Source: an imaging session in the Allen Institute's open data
# Visual cortex bears a trace of recent pictures in a mouse that has stopped playing

This mouse was trained to lick when a picture changed. On this day she collected five free drops of water and three earned ones, all within the first two minutes. She then missed 336 changes in a row and ran 1.2 kilometres in the hour.

Her licking suggests that she ignored the screen. Her legs say otherwise. She went on braking slightly when the picture changed, and she braked harder the longer that picture had been away. The pooled response of axons and dendrites in her visual cortex grew in the same way, over a minute or more, although the task needs only half a second of memory. Meanwhile one recorded excitatory cell in six worked in counterphase to the screen, suppressed by the pictures and active in the gaps between them.

## The circuit and the experiment

The recording follows 87 excitatory neurons in the primary visual cortex of a 130-day-old female mouse. They lay 375 micrometres deep, probably near the top of layer 5. Pyramidal cells in that layer combine input from the thalamus, the upper layers and other cortical areas, and some send the result to subcortical structures that guide movement.

The cells made the calcium indicator GCaMP6f, which brightens when they fire, and were imaged 31 times a second. Cells that never fired would have been missed. Responses are given as percentage changes in brightness. The tissue between the cell bodies, the neuropil, glows too. It gives a pooled measure of nearby excitatory axons and dendrites, and an estimate of its contribution has been subtracted from the cells.

The head-fixed mouse stood on a freely turning disc. One of eight photographs flashed for 250 milliseconds, followed by 500 milliseconds of grey, and typically appeared about a dozen times before another replaced it. She knew these pictures from 18 earlier sessions. One thing was new: for the first time, flashes were occasionally left out, 194 in all. Five minutes of grey came before and after the task, and a 30-second film, shown ten times, ended the session.

The basic visual responses were ordinary. The neuropil began to brighten about 50 milliseconds after each flash. Forty-two neurons, here called picture cells, responded by at least 2% to one or more photographs, reaching half their peak at a median of 116 milliseconds. Of these, 26 responded to only one photograph. The population identified the picture on 95% of single held-out flashes, where chance is 12.5%. Another 14 neurons, the gap cells, were active between flashes. The remaining 31 were quiet, responding weakly or not at all.

## Seven findings

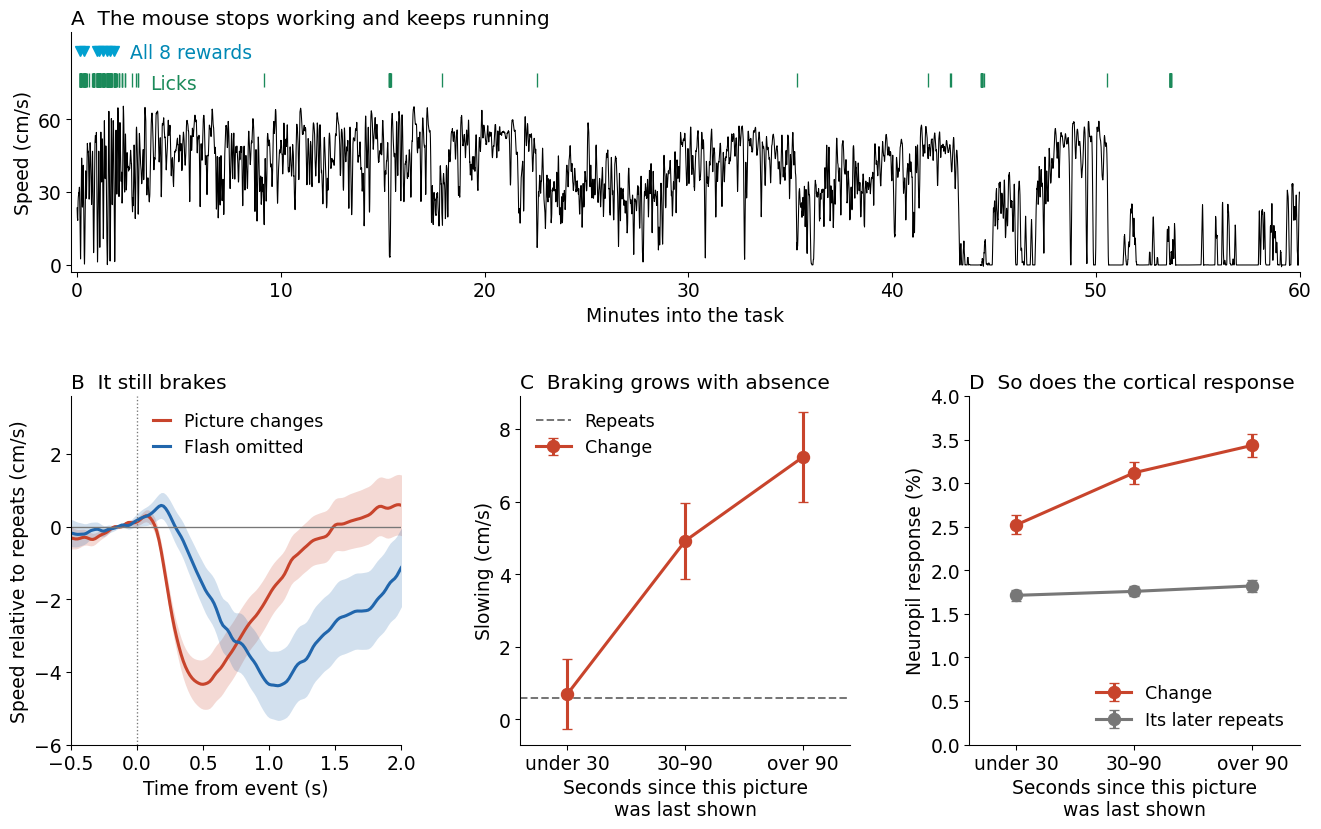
*Running and licking across the hour (A), the slowing after changes and omissions (B), and the effect of a picture's time away on slowing (C) and on the neuropil (D). Bands and bars in all figures are standard errors.*

### 1. Changes still reach the legs

At each of the first eight changes the mouse stopped almost dead and drank. After she gave up licking, a remnant of that stop survived. Across 256 changes met at a run and without a lick, her speed began to fall at about 0.2 seconds. By half a second it was 4.5 cm/s lower than after an ordinary repeat, about a tenth of her pace.

The effect was modest on single trials, with only 16% of changes producing a slowing that 5% of repeats would match. It shrank from 7.7 cm/s in the first ten minutes after she quit to about 3 cm/s in the second half of the hour, but it did not vanish. It also depended on the incoming picture, ranging from 10 cm/s for one photograph to nothing for two others.

Omitted flashes slowed her by a similar amount. That slowing began about 0.45 seconds after the flash was due, before the next one arrived, so she was reacting to the prolonged blank itself. Mice in a larger study of this task also slowed after omissions, even when no reward was available (Nitzan and Buzsáki, 2025).

The braking could be an orienting reflex or the first step of the trained stop-and-lick routine. In either case, a missed trial here does not imply an unseen change.

### 2. The neuropil carries a trace of a picture for a minute or more

When the incoming picture had last been shown less than 30 seconds earlier, the mouse slowed by 0.7 cm/s, no more than after a repeat. After an absence of 30 to 90 seconds she slowed by 4.9 cm/s, and after a longer absence by 7.2 cm/s.

The neuropil followed the same order, responding by 2.5%, 3.1% and 3.4%. Its responses to later repeats of those same pictures hardly differed, at 1.7% to 1.8%. Time away therefore acted mainly on the picture's first reappearance.

With picture identity, running speed, pupil size and time in the session allowed for, length of absence correlated at 0.41 with the neuropil response and 0.29 with braking. Shifts of the eye explained neither. The neuropil relation was equally strong early and late in the session, and held even among absences longer than a minute. The relation with braking was weak in the earlier half of the changes, at 0.17, and clear in the later half, at 0.36.

The picture cells themselves showed little of this. They responded by about 2.5% after short and long absences alike, and the slight trend that remained could be stray light from the neuropil. The trace may therefore belong to inputs from other layers or areas.

Cortical activity also gave slight warning of the act. A larger neuropil response in the first 200 milliseconds preceded harder braking, with a correlation of about 0.2. That link halved and became uncertain once time away was allowed for, and the picture cells did not reliably predict braking. Cortex and legs may simply share a source of recency information.

The probable mechanism is picture-specific adaptation that recovers slowly. Modelling of this task suggests that synapses weakened by recent use can supply the memory needed to detect a change (Hu and colleagues, 2021). Those model synapses recover within seconds, so a trace that outlasts several intervening pictures needs a slower process. Whether time erases it or those pictures overwrite it cannot be told, because the two go together.

### 3. Cells adapt least to their favourite picture

The neuropil responded 1.8 times as strongly to a change as to later repeats, and most of that excess was gone by the second flash. The fluorescence of the picture cells rose only 1.3 times as much. For each cell's favourite picture the factor was 1.0 to 1.2, depending on how calcium lingering from the previous flash is treated, against 1.5 for its other pictures.

Individual neurons disagreed even about the sign. Between five and ten of the 42, again depending on that lingering calcium, reliably preferred the first flash of their favourite picture. Five did the reverse, giving only 43% to 62% of their later response when the picture first appeared.

The excess response to a change was not a by-product of movement. It remained on trials with no braking, no eye movement or no appreciable shift of the brain. Its size in cell bodies is less secure. Counting only sharp calcium transients gives a factor of about 2.2, above that of the neuropil, although favourite pictures still adapt least.

One reading is that a change briefly recruits many weakly driven cells and inputs, which drop out on repetition, while well-matched neurons keep reporting the picture. A change would then broaden the active population as well as strengthen it. The neuropil includes processes from other layers and areas, however, so its adaptation could originate elsewhere.

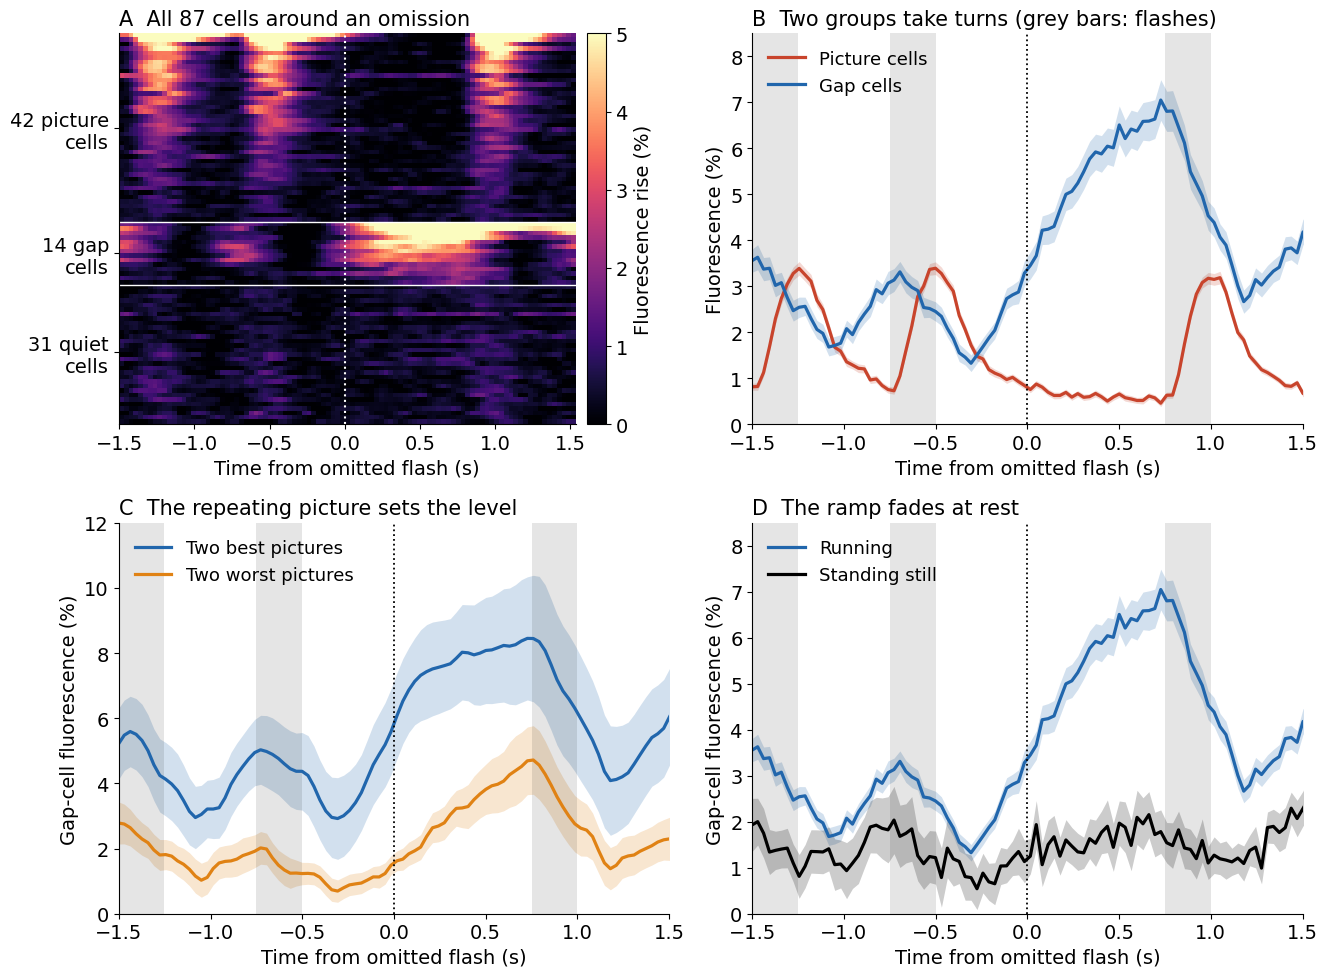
*Picture cells and gap cells alternate during running (A, B). The dotted line marks the missing flash. Gap activity depends on which picture is repeating (C) and on whether the mouse runs (D).*

### 4. One cell in six is suppressed by pictures and rebounds in the gaps

The 14 gap cells, 16% of the sample, lay scattered among the others. On a steady grey screen they were the busiest group in the field, supplying 59% of all activity inferred from calcium transients.

While the mouse ran, a flash cut their activity within about 100 milliseconds to roughly a third of its level on steady grey. They began to recover about a quarter of a second after the picture disappeared, and had reached twice the steady level when the next flash was due. These ratios are rough, because the steady level itself doubled between the start and the end of the session. Their rise was also present in the raw light from the cell bodies, so it is not an artefact of removing the neuropil. One of the 14 was also excited by a single photograph.

When a flash was omitted, the gap cells kept going. Their fluorescence rose from 1.5% at the trough to 3.1% when the flash was due, and to 6.7% by the end of the long blank. During omissions they supplied 86% of the inferred activity, three of them alone about half, while the picture cells fell nearly silent. This was an average over intermittent firing: a typical gap cell gave a clearly enlarged response on only about one omission in six.

There was no sign of a surprise signal. The ramp did not steepen when the flash failed to come, climbing 6.9 percentage points per second just before and 6.1 just after. Nor did the earliest omissions, which should have been the most surprising, evoke more. During running the rise averaged 2.5% in the first ten minutes and 5.6% afterwards. Ramps in ordinary gaps grew too, from 1.0% to 1.7%, as did activity on steady grey, so the growth may be a general drift in these cells and need not reflect learning about omissions.

Other work points the same way. Visual cortical firing ramps without interruption through omitted flashes (Nitzan and Buzsáki, 2025), and similar ramps occur in naive mice given irregularly timed stimuli (Huang and colleagues, 2026). In the upper layers, omission ramps in this task are prominent in the inhibitory neurons called VIP cells and rare in excitatory cells (Garrett and colleagues, 2020). Huang and colleagues, however, found suppression and ramping in 17% to 24% of upper-layer excitatory cells in a higher visual area, so gap cells need not be special to this depth.

The likeliest mechanism is inhibition recruited by each picture, followed by release. The overshoot above the steady level suggests an added rebound or a delayed response to the picture's disappearance.

The rebound also carries some content. In ordinary gaps, all 14 cells reached different levels with different pictures. Late in an omission, about a second after anything had been on the screen, they stood at 8.2% with their two best pictures and 4.2% with their two worst, ranked on separate trials. From the gap cells alone the absent picture could be named 25% of the time, twice chance. But the difference was already about as large when the flash was due, and evidence that it reflects fresh firing was weak. It may be a lingering sensory after-effect, and nothing shows that the mouse uses it.

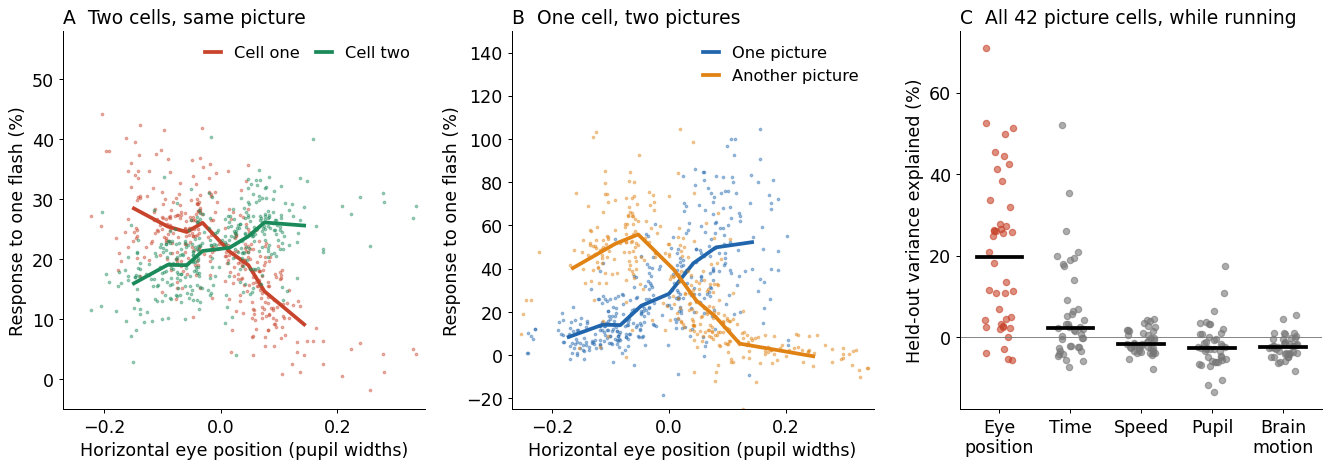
*Each dot in A and B is one flash, and the cells are clear examples. In C each dot is a cell and the bars are medians.*

### 5. Part of a cell's apparent noise is where the eye points

The mouse's eye jumped sideways about once every eight seconds and drifted between jumps. Its usual range was a third of a pupil width, very roughly ten degrees. That was enough to take some neurons from a strong response to almost none.

During the long run, horizontal eye position affected the response to the favourite picture in 34 of the 42 picture cells. It predicted a median of 15% to 20% of the flash-to-flash variance on held-out trials, and 71% in the most sensitive cell. Elapsed time predicted a median of 2%, although a few cells drifted considerably. Running speed, pupil size and brain motion predicted essentially nothing in the typical cell.

The effect was immediate. When the eye moved between two consecutive flashes of one picture, responses stepped by about the amount expected from the new position. It was also balanced, with 18 cells favouring one direction and 16 the other. Three of the 16 cells that responded to several pictures clearly reversed their preferred direction from one picture to another.

A general change in excitability cannot produce such reversals. A receptive field sliding across a photograph can, because the same movement brings a useful feature into view in one picture and removes it in another.

Eye position also made neurons look coupled. Among 145 pairs sharing a favourite picture, 34 had strongly correlated or anticorrelated fluctuations, beyond 0.3 in either direction. Only seven did once eye position was allowed for.

### 6. Running acts as a switch on both groups

The mouse ran almost without pause for 43 minutes and then alternated between running and resting. In that last stretch, picture cells responded to their favourite picture by 9.6% during running and 3.1% at rest. The response was smaller at rest in 41 of the 42 cells. The ordinary ramp of the gap cells fell from 2.4% to 0.5%, and was smaller in all 14. Identification of the picture dropped from 97% to 81%, and to under 60% when only the fresh rise at each flash was counted.

Fatigue and fading of the indicator do not explain this, because late running bouts restored the responses seen earlier, 9.6% against 9.2%. The difference also survived matching for eye position. Pupil size was not sufficient either: on the 43 resting flashes with a pupil about as wide as during running, responses were still about half the running level.

Running faster added nothing. Responses above 50 cm/s were, if anything, smaller than those at 5 to 20 cm/s. What mattered was whether she was moving at all.

That pattern fits acetylcholine. In other mice, cholinergic axons in visual cortex signal locomotion in a nearly on-or-off way, and stimulating them enhances responses in layer 5 (Yogesh and Keller, 2024). Acetylcholine was not measured here, and stronger thalamic input or reduced inhibition could also contribute.

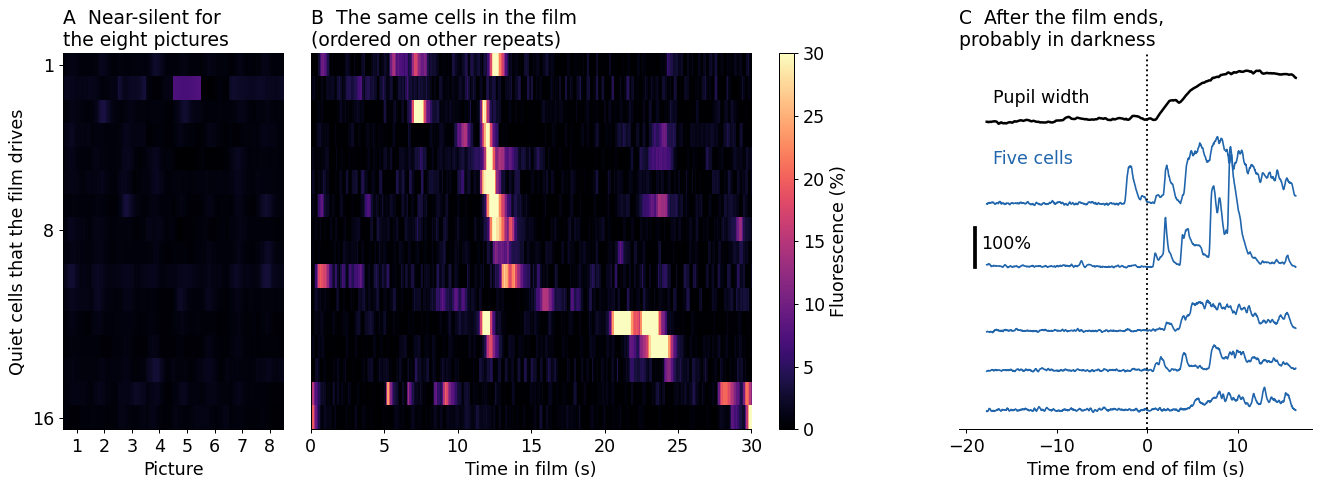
*Sixteen quiet cells during the pictures (A) and the film (B), on the same colour scale. Five cells become strongly active after the film ends (C).*

### 7. A film wakes half of the quiet cells

Sixteen of the 31 quiet cells responded repeatably to the film, as did most picture cells and gap cells. The median response of the 16 at their best moment was 26% on held-out repeats, against 1% for their best photograph. The bursts lasted about a second, and many fell near the same point, some 12 seconds in. Comparing running periods alone, the quiet group was 3.6 times as active during the film as late in the task. A cell's peak response to the photographs said almost nothing about its peak in the film, with a correlation of 0.11 across all cells.

These neurons may need motion, or features that eight stills happen to lack. Long familiarity with the photographs might also have weakened their responses. This session cannot separate those explanations.

The last seconds held one more surprise. After the film ended, the pupil roughly doubled in width, which suggests that the screen went dark. Five neurons, four of them from the quiet group, then averaged 25% to 106% above baseline for 11 seconds. Each was at least twice as active as in any equally long stretch of the preceding 75 minutes. They may be cells that steady light holds down. But the mouse, still until then, probably began to move as well, because her brain started to shake as it did during running. Earlier running bouts never drove these cells so hard, yet this happened once, with neither the screen nor running recorded, so the cause is a guess.

## What this session adds

In this patch of deep cortex, a neuron's response to a familiar picture depended on whether the mouse was running, where her eye pointed and, more weakly, whether the picture had just changed. A longer trace of recent pictures showed in the surrounding neuropil and in her stride. Picture cells reported the flashes and gap cells filled the intervals, and both continued long after the last reward.

These are observations from one field of view in one mouse. With only three earned rewards, they cannot show how the circuit differs when she is working, or why she stopped. They do show that her failure to lick was not a failure of this cortex to tell the pictures apart.

